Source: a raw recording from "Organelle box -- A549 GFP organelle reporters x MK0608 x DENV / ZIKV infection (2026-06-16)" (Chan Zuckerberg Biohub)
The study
Live human lung adenocarcinoma A549 cells, each well carrying one GFP organelle marker and one mCherry virus reporter, are filmed with or without virus and with the antiviral MK-0608 (described as blocking viral genome replication) or its solvent DMSO.

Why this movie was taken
It is one of 16 fields of the dengue plus 30 µM MK-0608 condition, not chosen for what it shows; fields of a well may overlap and are not independent replicates. Companion wells are uninfected or dengue-infected, with drug or DMSO. Top left: GFP-SEC61B (endoplasmic reticulum), maximum projection that may not span the whole cell depth. Top right: label-free phase, one plane. Bottom left: mCherry pAL40, a dengue infection sensor; from general knowledge, such sensors are anchored in the endoplasmic reticulum and enter the nucleus once the viral protease cuts them. Bottom right: merge, GFP green, mCherry magenta. Four frames at 0, 6, 12 and 18 h after the first; filming began a few hours after virus addition, dose not given. 0.353 µm per pixel. Spinning-disk confocal, fixed contrast, gamma 0.7; bright parts can saturate. Bleaching, drift and focus are uncorrected, and events between frames are unseen.

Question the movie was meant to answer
How do the sensor, the endoplasmic reticulum marker and the cells behave over 18 h in dengue-exposed cells given MK-0608?

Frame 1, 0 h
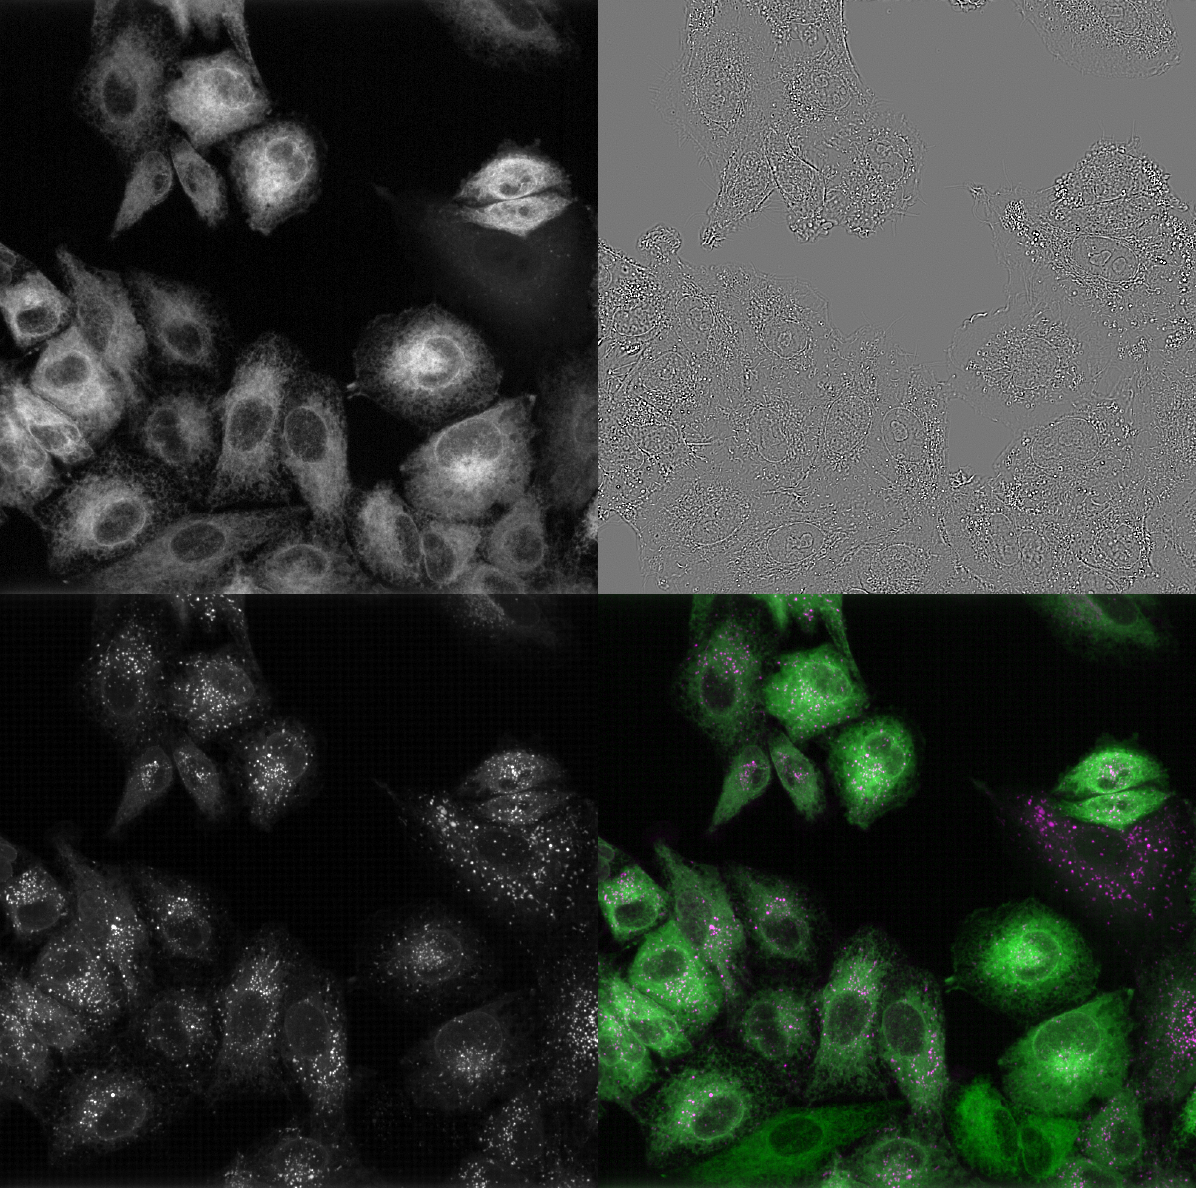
These A549 lung cells carry two proteins that should start out on the same membrane. GFP-SEC61B, a translocon subunit, marks the endoplasmic reticulum (ER), where dengue virus translates its polyprotein and builds its replication sites. The mCherry sensor is, in general designs, tethered to the ER until the viral NS2B-NS3 protease cuts it, freeing mCherry to enter the nucleus. MK-0608 is known as a nucleoside analogue that acts on the viral polymerase rather than the protease, so a silent sensor would mean too little protease accumulated, not that the enzyme was inhibited.

At this early stage the sensor reports no clear infection: nuclei are darker than the cytoplasm in most cells that express it, and where they are not, SEC61B is also bright over the nucleus, as expected from ER above or below it. Dengue wells without drug look the same at this time. Sensor signal is faint and reticular, plus many bright puncta, often beside the nucleus. SEC61B does not concentrate in these puncta, so they are probably lysosomes or autophagic bodies holding acid-stable mCherry, or sensor aggregates. The ER looks intact, with sharp nuclear envelopes and a network thinning toward the cell edge. Cells are spread and adherent. Expression varies: one broad cell has sensor puncta but almost no SEC61B, while an elongated cell shows the reverse and could barely report infection.

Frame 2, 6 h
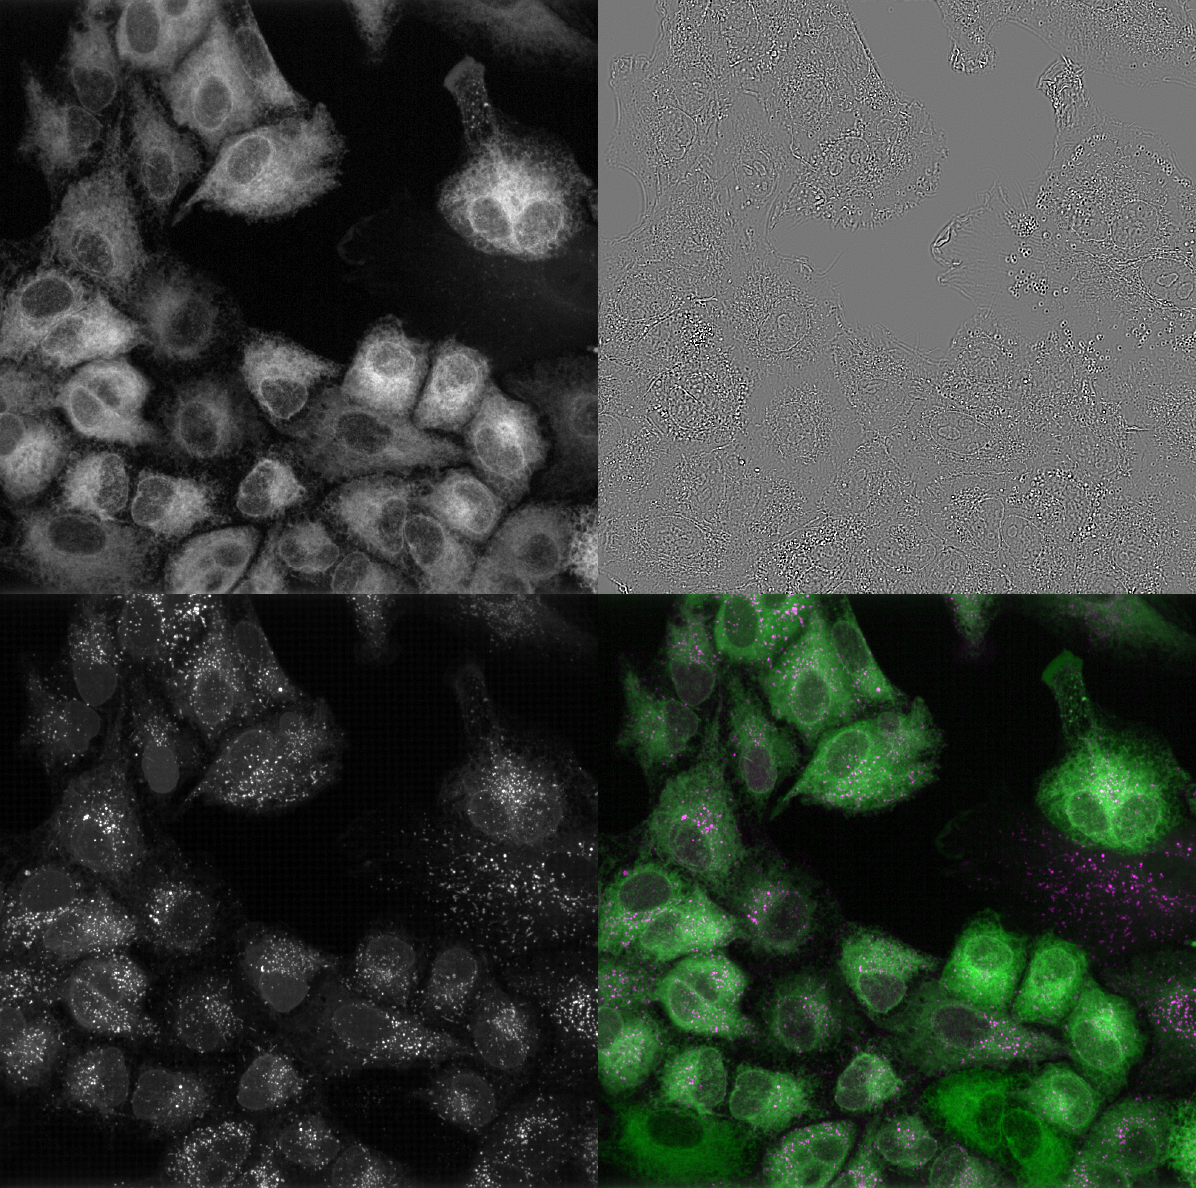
The sensor is now probably being cut in a very few cells despite MK-0608. One small cell of the upper-left group is clear: its nucleus holds a smooth mCherry haze nearly three times as bright as its cytoplasm, while SEC61B inside that nucleus stays low, so overlying ER is an unlikely source. Several other nuclei, including that of its neighbour toward the edge, are only about as bright as their cytoplasm. Uninfected cells can look like that too, so these are ambiguous. Incoming genomes can be translated before any replication, so early protease could explain the clear cell, as could incomplete drug block. Dengue-exposed cells in the DMSO well already show more filled nuclei at this time.

The culture stays healthy and has become more crowded. Two compact, matching cells near where one broad cell lay are probably its daughters, though migration could also bring cells in. Beside the SEC61B-poor cell, where two compact cells lay pressed together, there is now one spread cell with two nuclei. Late reversal of division or fusion could produce this, but a different cell may have moved in. The SEC61B-poor cell has spread a broad lamella and its sensor puncta have scattered. SEC61B still outlines intact nuclear envelopes and a reticular ER, without obvious collapse or large-scale remodelling.

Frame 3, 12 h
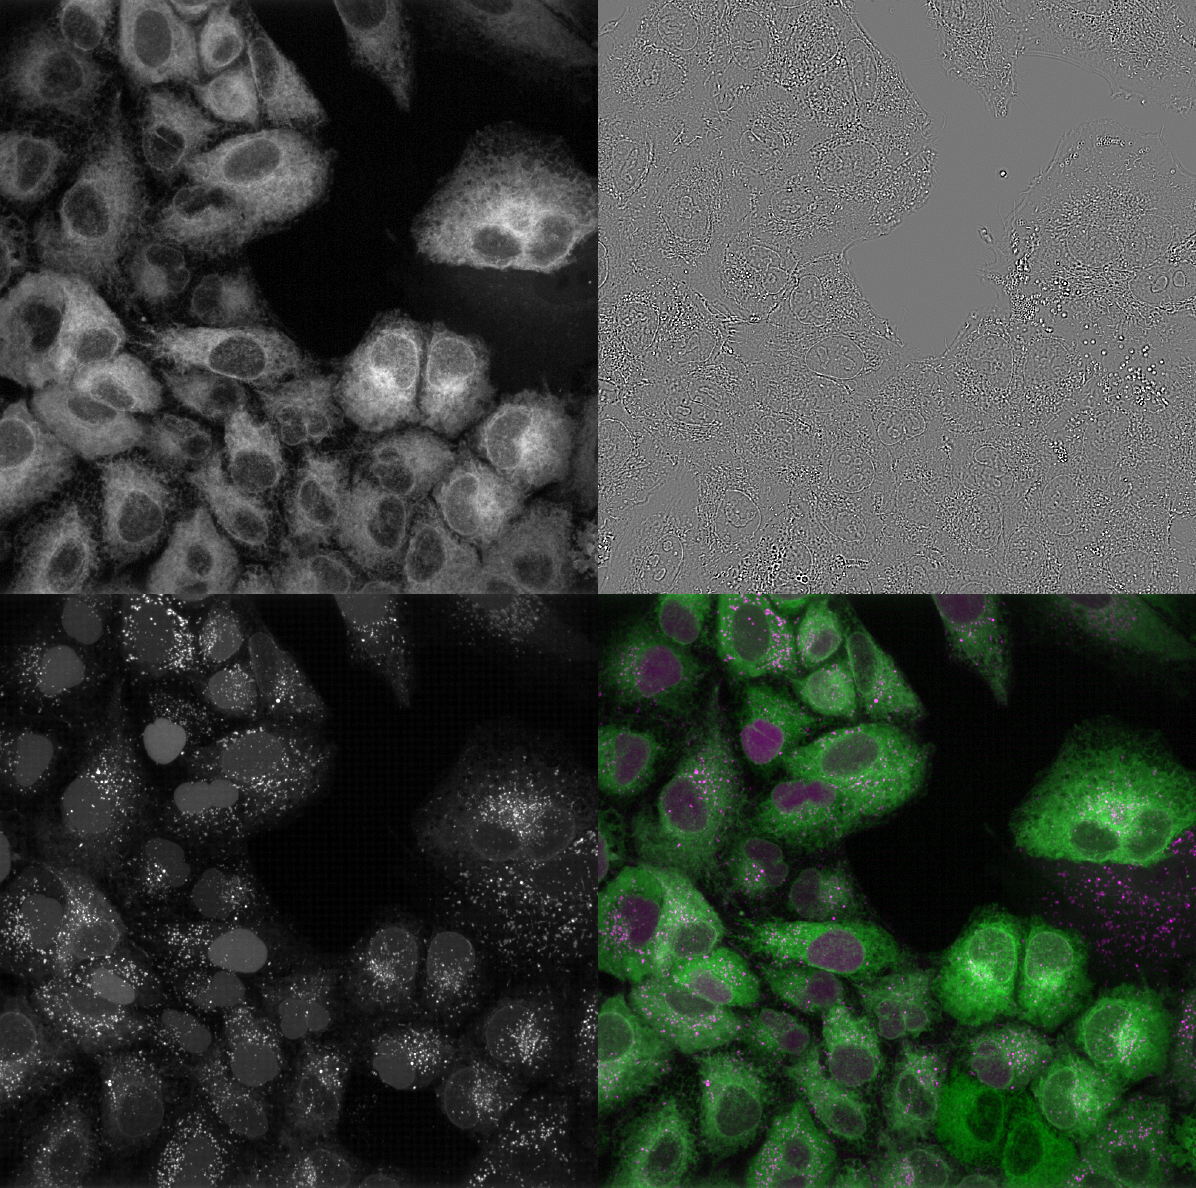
Sensor cleavage has clearly advanced in many cells, so dengue protease is probably active despite MK-0608. Smooth mCherry now exceeds the cytoplasm in about half the nuclei, most strongly in several upper-left cells and an elongated cell at the edge of the gap, including the small cell that led at 6 h or one close to its place. SEC61B remains low inside most of these nuclei. Uninfected wells, with or without drug, show no such filling, so virus-independent release of mCherry is an unlikely cause. Freed mCherry can accumulate, so the rise may integrate past cutting as well as new protease. In the DMSO dengue well most nuclei are already brightly filled, so infection here appears delayed rather than blocked. The response is uneven: the large binucleate cell keeps dark nuclei, and two neighbouring SEC61B-positive cells lack sensor and cannot report.

Some sensor-positive nuclei are indented beside denser SEC61B, but indented nuclei and similar juxtanuclear ER also occur in uninfected cells, so this is not evidence of viral remodelling. The compact, intensely bright juxtanuclear ER masses that DMSO-treated dengue cells have formed by now are absent. Cells remain attached and motile; the binucleate cell has withdrawn its tail and spread, and two compact upper cells are probably new daughters.

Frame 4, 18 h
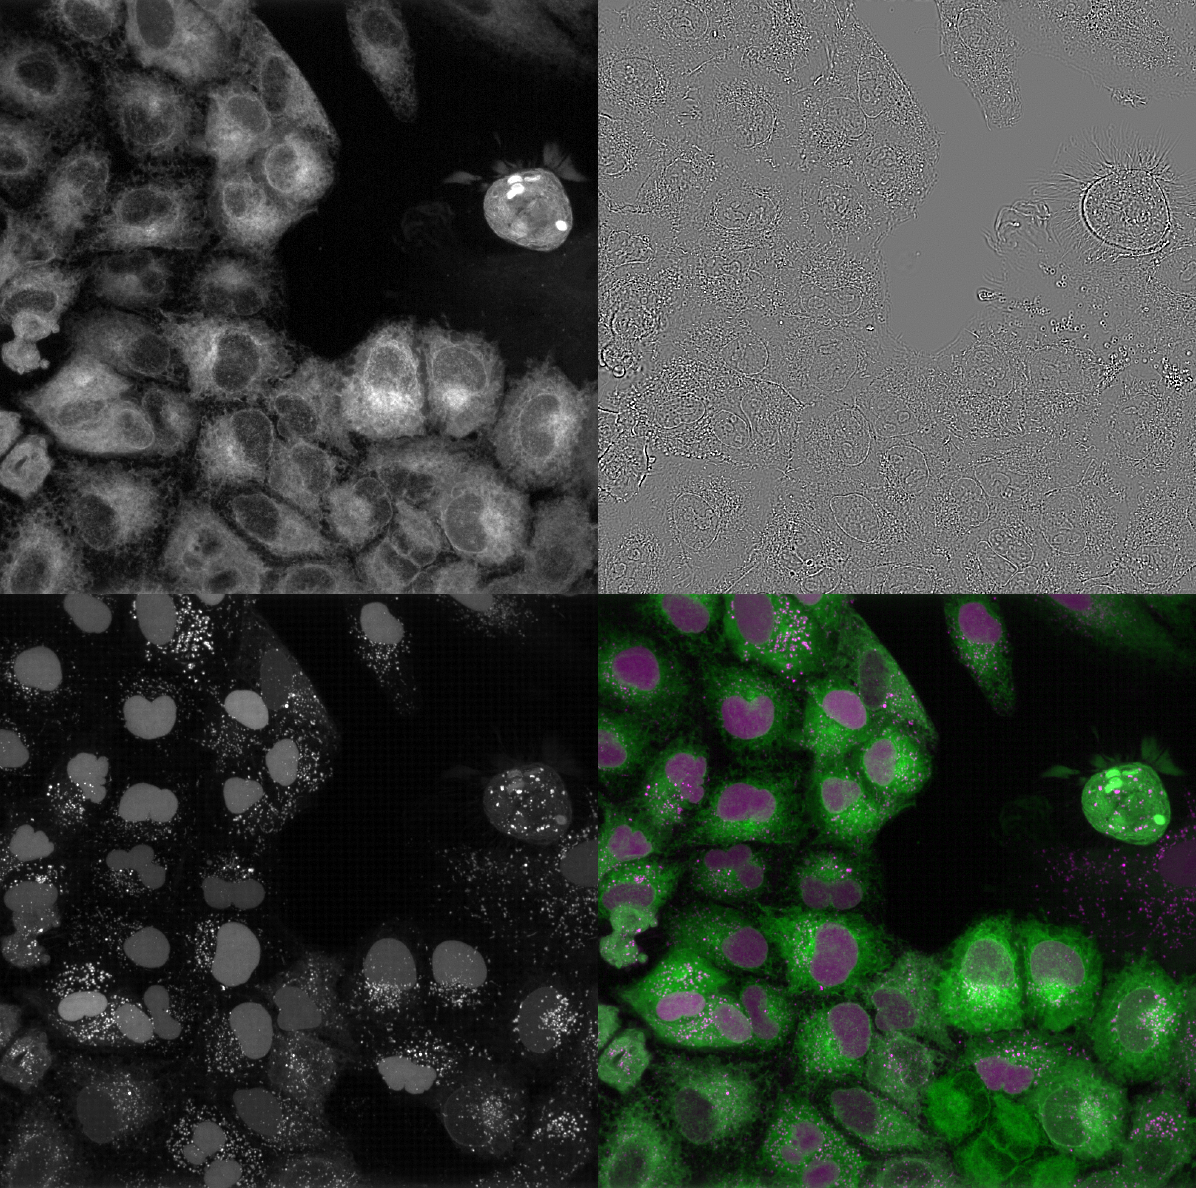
Sensor cleavage has spread and intensified, so dengue protease probably kept accumulating despite MK-0608. Roughly four in five scored nuclei now hold smooth mCherry at least twice as bright as their cytoplasm, many of them far brighter, and the paired cells beside the gap have gone from faint to clear nuclear signal. In strong responders the reticular cytoplasmic sensor has largely gone, leaving nuclei and puncta, as expected if the tethered pool is being cut faster than it is replaced. New and rising responders this late fit ongoing replication better than translation of incoming genomes alone. Filling still falls short of what the DMSO dengue well reached six hours earlier, which fits a drug-imposed delay. Some cells still lag, including one slender cell at the gap edge.

Several positive cells have kidney-shaped or lobed nuclei with denser SEC61B in the notch, but SEC61B is no more concentrated than in uninfected cells, which also have lobed nuclei. The ER therefore stays reticular while the sensor is cut. Dengue cells in DMSO instead carry compact bright juxtanuclear ER masses, resembling the perinuclear replication compartments described for flaviviruses [PMC10754076].

The binucleate cell, whose nuclei had stayed dark, has probably rounded up, leaving retraction fibres and bright SEC61B clumps. Without a visible spindle or chromosomes, mitosis and early death remain open. Small, lobed cells at the left margin may be dying, but most cells stay spread and attached.

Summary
The sensor should start tethered to the endoplasmic reticulum (ER), where dengue polyprotein is made, and reach the nucleus only after the viral protease cuts it. At 0 h it was reticular and punctate, and no nucleus was clearly positive while GFP-SEC61B outlined an ordinary ER. At 6 h one nucleus was clearly positive and others ambiguous. By 12 h about half the nuclei outshone their cytoplasm, and by 18 h about four in five were at least twice as bright, with late responders such as the pair beside the gap. Protease therefore probably accumulated cell by cell despite MK-0608, with replication the likeliest source. The reticular cytoplasmic sensor dimmed in strong responders, as expected if the tethered pool is being used up. The ER kept its network and nuclear envelopes; the denser SEC61B in nuclear notches was no greater than in uninfected cells. The culture became more crowded, probably through division and migration. Most cells stayed attached, but one binucleate cell, with no nuclear sensor at 12 h, rounded up and a few left-margin cells look unhealthy by 18 h.

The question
With its companion wells, the movie answers much of it. Nuclei are negative at 0 h, almost all negative or ambiguous at 6 h, positive in about half the cells at 12 h and in most at 18 h, with laggards remaining. Uninfected cells, with MK-0608 or DMSO, do not fill their nuclei over 18 h, so the response depends on virus exposure. Dengue cells in DMSO respond earlier: most nuclei are filled by 12 h, further than drug-treated cells reach at 18 h. MK-0608 therefore appears to delay infection by about six hours rather than stop it, plausible because its reported EC50 against dengue and related viruses, 5 to 15 µM in other assays [PMC4862633], is not far below 30 µM. The ER difference is sharper: DMSO-treated dengue cells gather SEC61B into compact juxtanuclear masses from 12 h, while drug-treated cells stay at the uninfected level. Only one well per condition, and one or two fields of each, were compared, so well-to-well differences cannot be excluded. Cells without sensor cannot be scored, and six-hour gaps hide onset times and divisions.

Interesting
1. The paired cells beside the gap turned clearly positive together between 12 and 18 h. They are probably sisters, having appeared by 6 h near where one broad cell lay, and could have inherited similar viral loads or drug metabolism, or been infected together as neighbours. The shared timing is fairly sure, the kinship a guess. Frequent imaging with lineage tracking, comparing sisters with unrelated neighbours, would test it.

2. Bright sensor puncta persist at 18 h while nuclei fill and the reticular pool fades. Similar puncta fill uninfected cells, so they form without virus and may be a protease-inaccessible pool, probably lysosomal or aggregated. Persistence is clear, identity uncertain. LysoTracker or LAMP1 staining, and a cleavage-site mutant sensor, would test it.

3. In drug-treated cells the sensor is cut without visible ER condensation. At 18 h nuclear filling approaches that of DMSO cells at 12 h, yet bright SEC61B concentrations were found in about 10% of sampled cell areas, as in uninfected wells, against 50 to 60% in DMSO at 12 h. Flaviviruses are known to concentrate ER in perinuclear replication compartments [PMC10754076], so a polymerase inhibitor might allow enough protease to cut a sensor that accumulates its signal, but too few viral proteins to build those compartments. Alternatively, condensation may simply come later. The difference is clear in these fields, the cause a guess. Longer filming, and double-stranded RNA or NS3 staining of cells matched for nuclear sensor, would test it.

